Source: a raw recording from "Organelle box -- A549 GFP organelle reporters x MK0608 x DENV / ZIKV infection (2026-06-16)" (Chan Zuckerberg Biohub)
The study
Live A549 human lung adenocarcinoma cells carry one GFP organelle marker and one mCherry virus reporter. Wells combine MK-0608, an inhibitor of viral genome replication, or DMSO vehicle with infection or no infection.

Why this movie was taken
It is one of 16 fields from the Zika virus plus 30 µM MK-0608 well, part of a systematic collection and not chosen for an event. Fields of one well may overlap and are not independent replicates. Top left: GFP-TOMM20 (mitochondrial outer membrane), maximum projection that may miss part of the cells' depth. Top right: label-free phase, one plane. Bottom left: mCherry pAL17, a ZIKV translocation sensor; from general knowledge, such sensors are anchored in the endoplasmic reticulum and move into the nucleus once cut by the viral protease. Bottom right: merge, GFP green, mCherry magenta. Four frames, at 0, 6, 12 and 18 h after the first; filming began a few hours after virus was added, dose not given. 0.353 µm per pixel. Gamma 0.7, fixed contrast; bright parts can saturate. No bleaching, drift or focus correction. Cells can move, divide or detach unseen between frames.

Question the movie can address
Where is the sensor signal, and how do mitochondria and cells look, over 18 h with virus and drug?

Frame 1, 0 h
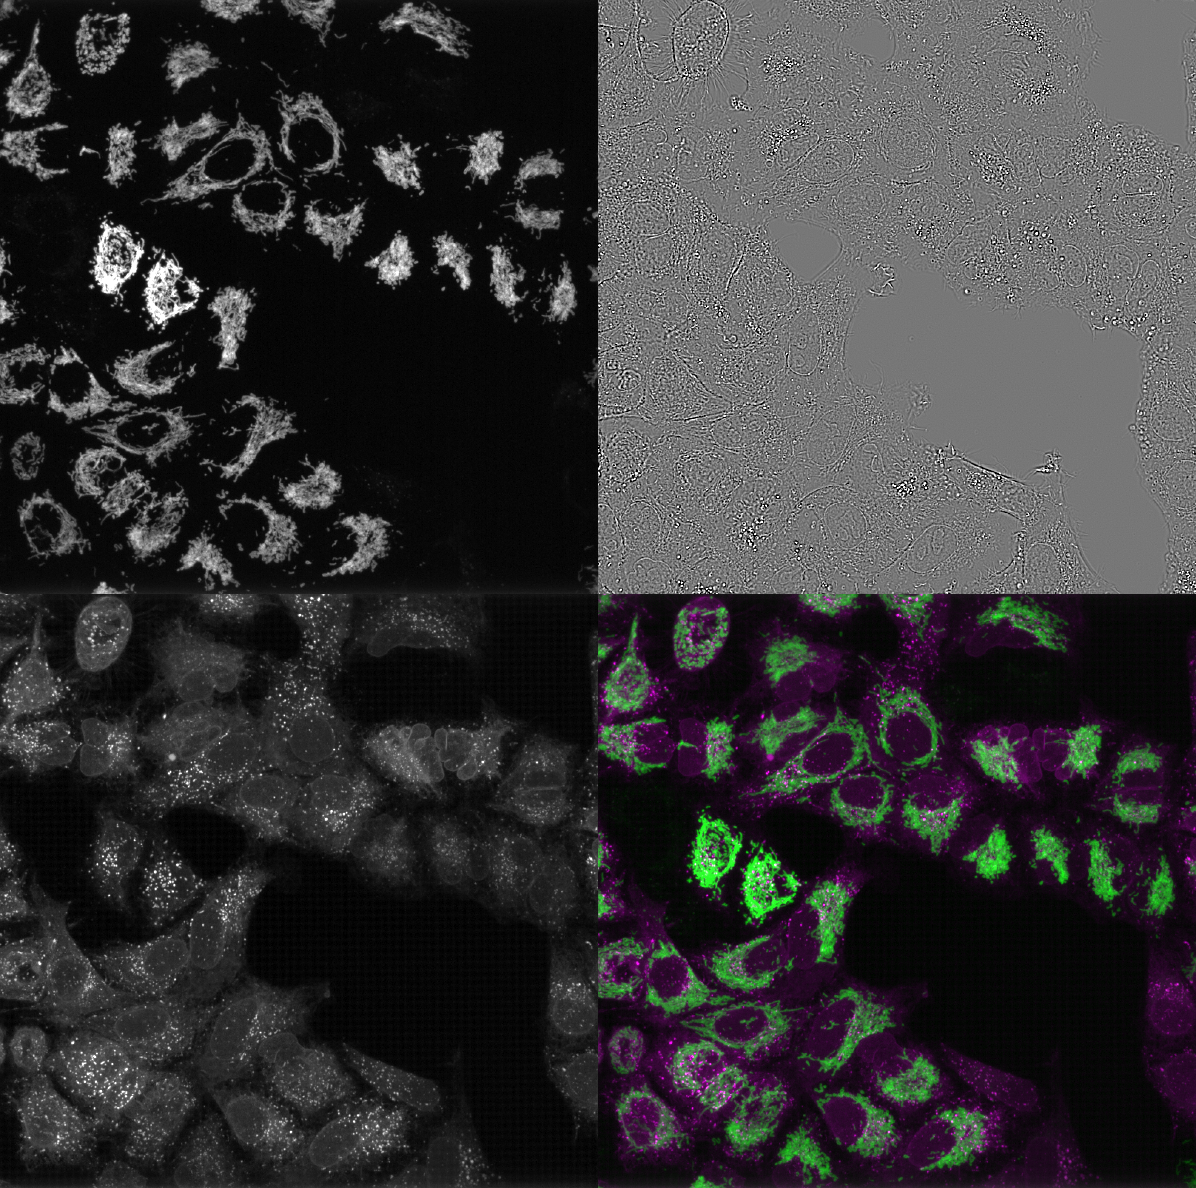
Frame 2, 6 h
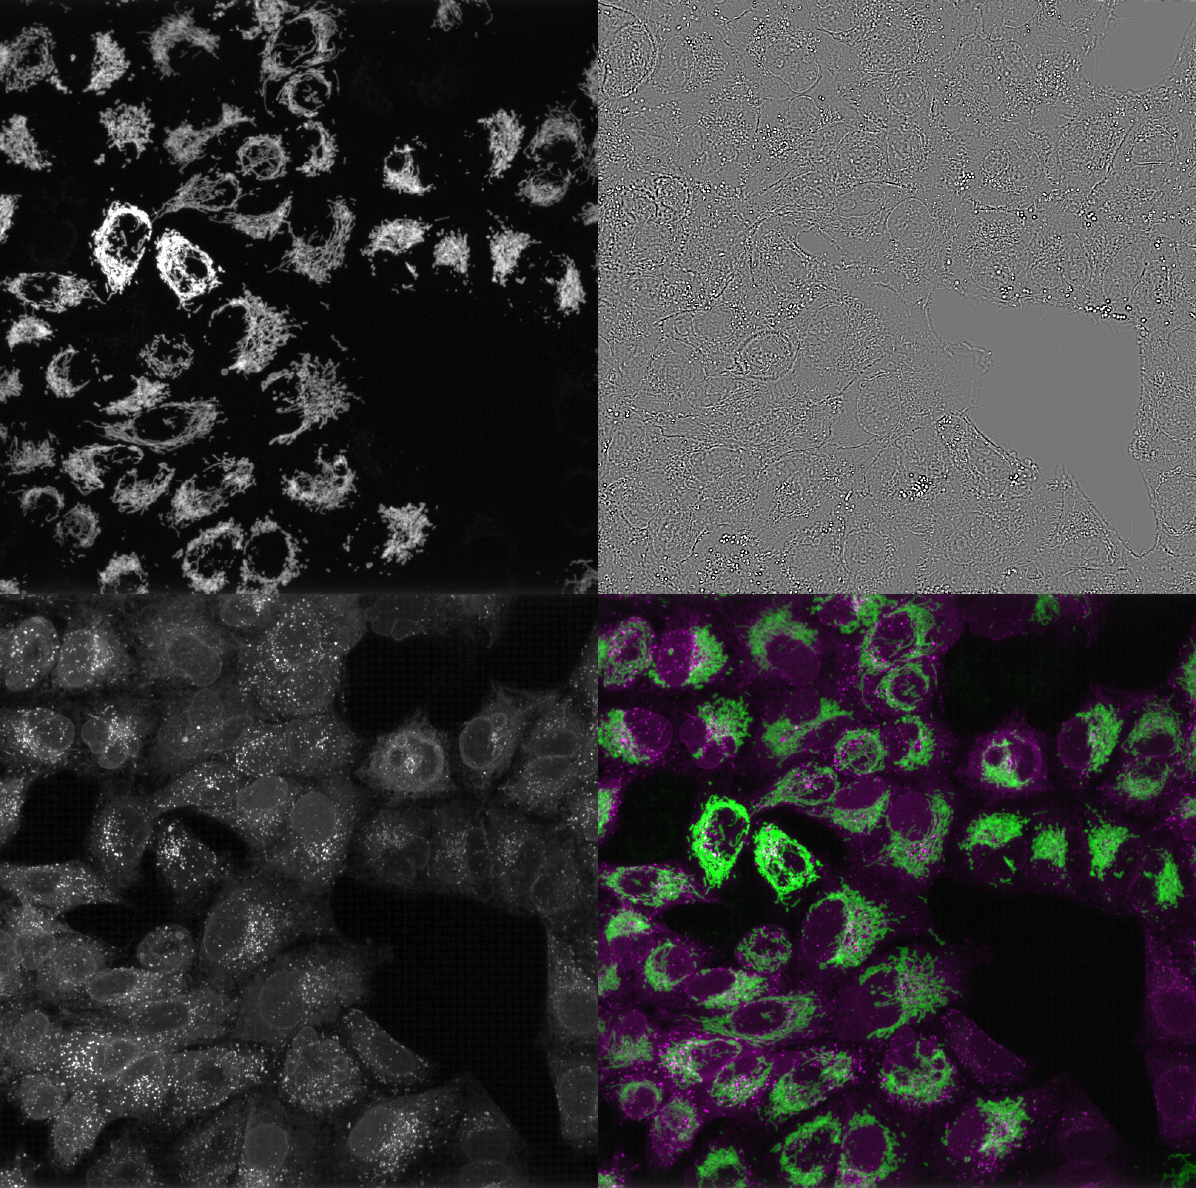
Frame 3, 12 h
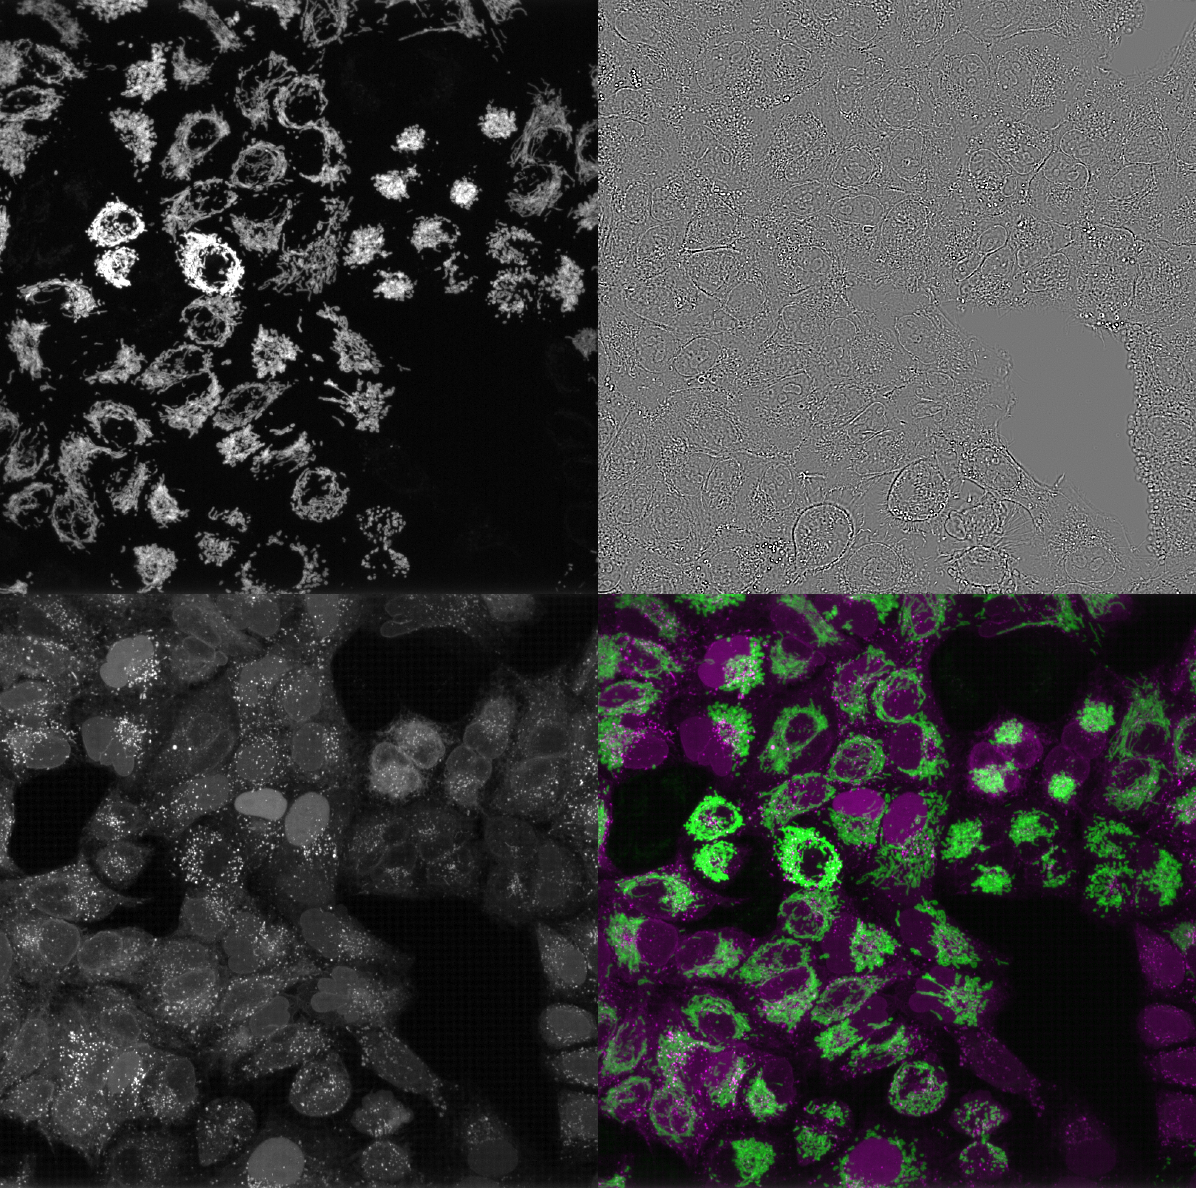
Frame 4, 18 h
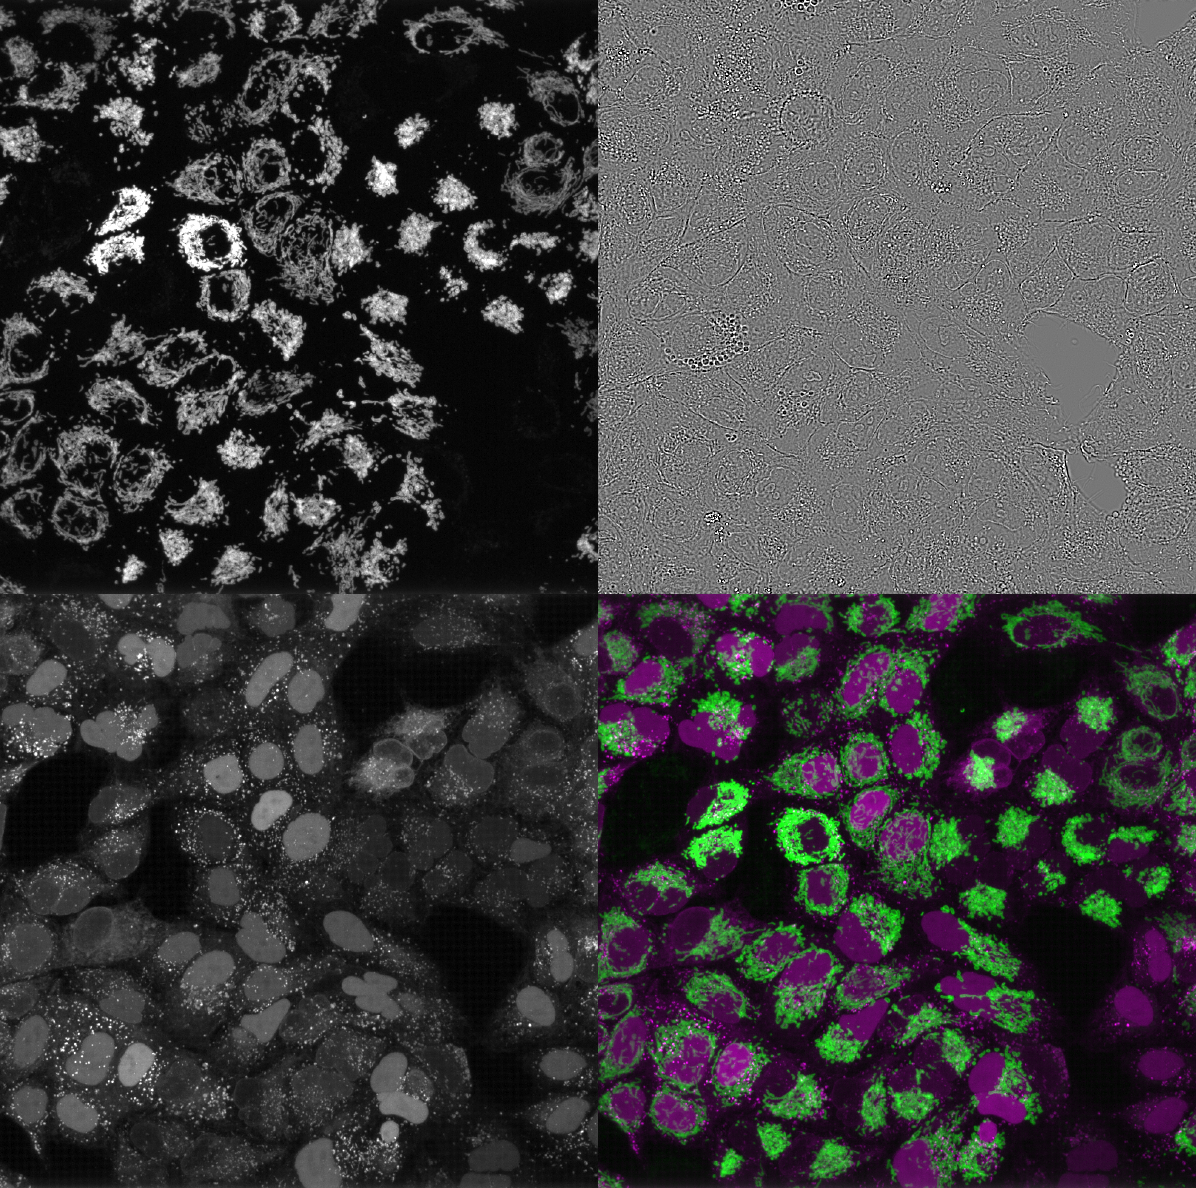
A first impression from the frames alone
Sensor reaches many nuclei despite 30 µM MK-0608, late and in a steep step. Frames: about 10 clearly nuclear cells at 12 h become about 30 at 18 h. The two earliest responders gain nuclear mCherry while their cytoplasm dims, as cleavage of an ER-anchored sensor predicts. Comparison wells in the notes: uninfected cells show almost none, and vehicle-treated infected cells get there about one frame earlier. Knowledge: a polymerase inhibitor should spare translation of incoming genomes but prevent amplification. Inference: the step could be replication escaping the drug, weak A549 activation of the nucleoside, slow buildup from incoming genomes, or sensor sensitivity to very little protease. The movie cannot choose between these.

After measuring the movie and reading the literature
Zika sensor still reaches nuclei under antiviral drug
In one well of Zika-infected lung cells given 30 µM of a drug meant to block copying of the virus genome, a viral-protease sensor had still entered the nucleus in about 67 of 149 cells by the last frame, against about 84 of 143 without the drug and 0 of 136 without virus.

What could not be tested comes first. There is one well per arm, no viral RNA, NS3, protease-inhibitor or non-cleavable-sensor control, and no record of virus dose or when drug was added. So the event is shown; its cause, and even that the drug caused the lag, are not.

Zika's protease is expected to cut this reporter off the endoplasmic reticulum and let it enter the nucleus (general knowledge; shown for a related sensor). It enters many nuclei with the drug present. In a shuffled eye count at 18 h, filled nuclei were seen in about 41 of 79 cells in D5_6 and 26 of 70 in D5_14, against 44 of 69 and 40 of 74 with vehicle and 0 of 136 uninfected. In D5_6, about ten filled nuclei at 12 h become 35-40 with dim ones at 18 h. In both early responders followed, the nucleus brightened 2.4- and 3.5-fold from 6 to 18 h while the surround dimmed by a third to a half.

Both drug fields are behind both vehicle fields at 12 h: 1.6-4.1% of cell area in bright nuclear plateaus against 8.7-10.1%. The size of the lag is uncertain: 0.1-6.4 h for D5_6 and 7-12 h for D5_14, with 6-h frames. By 18 h D5_6 matches one vehicle field. 'Steep step' and 'one frame later' are therefore looser than written.

Could processing make it? The mCherry projection is not stated, and a projection can lay ER over a nucleus; but this would occur in uninfected cells too, where no nucleus was filled. Bleaching, gain and saturation do not redistribute signal, and no repeated frames were found. Against my reading, the area measure alone barely separates D5_14 from a crowded uninfected field; the eye count does.

Incomplete inhibition is the likeliest cause. The nearest paper opened found that Zika replication in liver-type cells was reduced but not completely inhibited at up to 90 µM of this compound. In Vero cells, 22 µM cut RNA by 1.7 log10. Against that, 11 µM nearly abolished antigen there. An under-dosed well is a real rival. Translation from incoming genomes alone remains possible, but the largest gain after 12 h argues against it (inference).

What is left as new is a single-cell view, in these A549 fields, of a known kind of result. It is a useful caution that this drug well is not a 'no protease' control. Replicate wells with a dose series, viral RNA and NS3 staining would settle the cause.

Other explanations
1) Drug absent, late or inactive in D5, with lag from well-to-well infection differences. FOR: D5_6 41/79 vs C5_3 40/74; a single well per arm; timing of drug addition not given. AGAINST: both drug fields lag both vehicle fields at 12 h, D5_14 stays low. 0.2.
2) Protease from incoming genomes alone, no amplification. FOR: a polymerase inhibitor spares first-round translation and the sensor accumulates. AGAINST: in D5_6 and D5_14 the largest gain is at 12-18 h, whereas primary translation should start within hours and not accelerate (inference; a threshold in the sensor could mimic it). 0.15.
3) Virus-independent relocation (drug toxicity, division, crowding). AGAINST: 0/55 with drug, 0/81 in a crowded vehicle field. 0.02.
4) Imaging or display artefact. AGAINST: nucleus brightens while surround dims in 2 of 2 followed cells; same fixed contrast in negative fields. 0.01.
5) Host protease or leaky nuclei in infected cells. Not excluded by a control here (no dead-protease or non-cleavable sensor). AGAINST: most positive cells look spread and attached. 0.02.

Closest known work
NEAREST: PMC6300258 (opened): 7DMA (MK-0608) at 10, 30 and 90 µM on ZIKV in Huh7 and hepatocyte-like cells; replication reduced but not completely inhibited. Same drug, virus and general outcome. Differs: bulk RNA over days, other cells.
PMC4862633 (opened): same drug and virus in Vero; EC50 1.3-20 µM by assay, antigen nearly blocked at 11 µM, RNA onset 10-12 h. Differs: no sensor, no single-cell timing.
PMC9640912 (opened): ER-anchored protease sensor; nuclear entry from ~8 h in DENV, none in mock or with dead DENV protease; ZIKV protease cleaves it. Differs: U2OS, DENV, no polymerase inhibitor in the passages read.
PMC12336820 (opened): same sensor family, entry from ~12 h, cleavage motif shifts timing. No polymerase inhibitor in the passages read.
PMC12737359 (opened): 7DMA on Usutu virus, 10-100-fold drops at 50-100 µM, differing by cell line and time.
PMC7962015 (not opened; abstract): sofosbuvir delays ZIKV breakthrough.
LEFT AS NEW: only the single-cell sensor readout of this drug with ZIKV in A549.

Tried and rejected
Automatic nucleus detectors (a check crashed) marked ER humps in uninfected cells and missed lobed nuclei; not used. Bulk percentiles were too blunt. The plateau threshold of 180 was chosen after seeing 120-220: at 120 A5_4 (21.8%) equals infected fields, at 150 A5_4 (8.0%) is close to D5_14 (10.5%), and even at 180-220 D5_14 stays close to A5_4. The blind eye count was added for that reason. My earlier single delay figure of 3-4 h for D5_6 was too narrow; a check gives 0.1-6.4 h. D5_1, D5_10, B5_1 and B5_8 were not opened (limit of five).

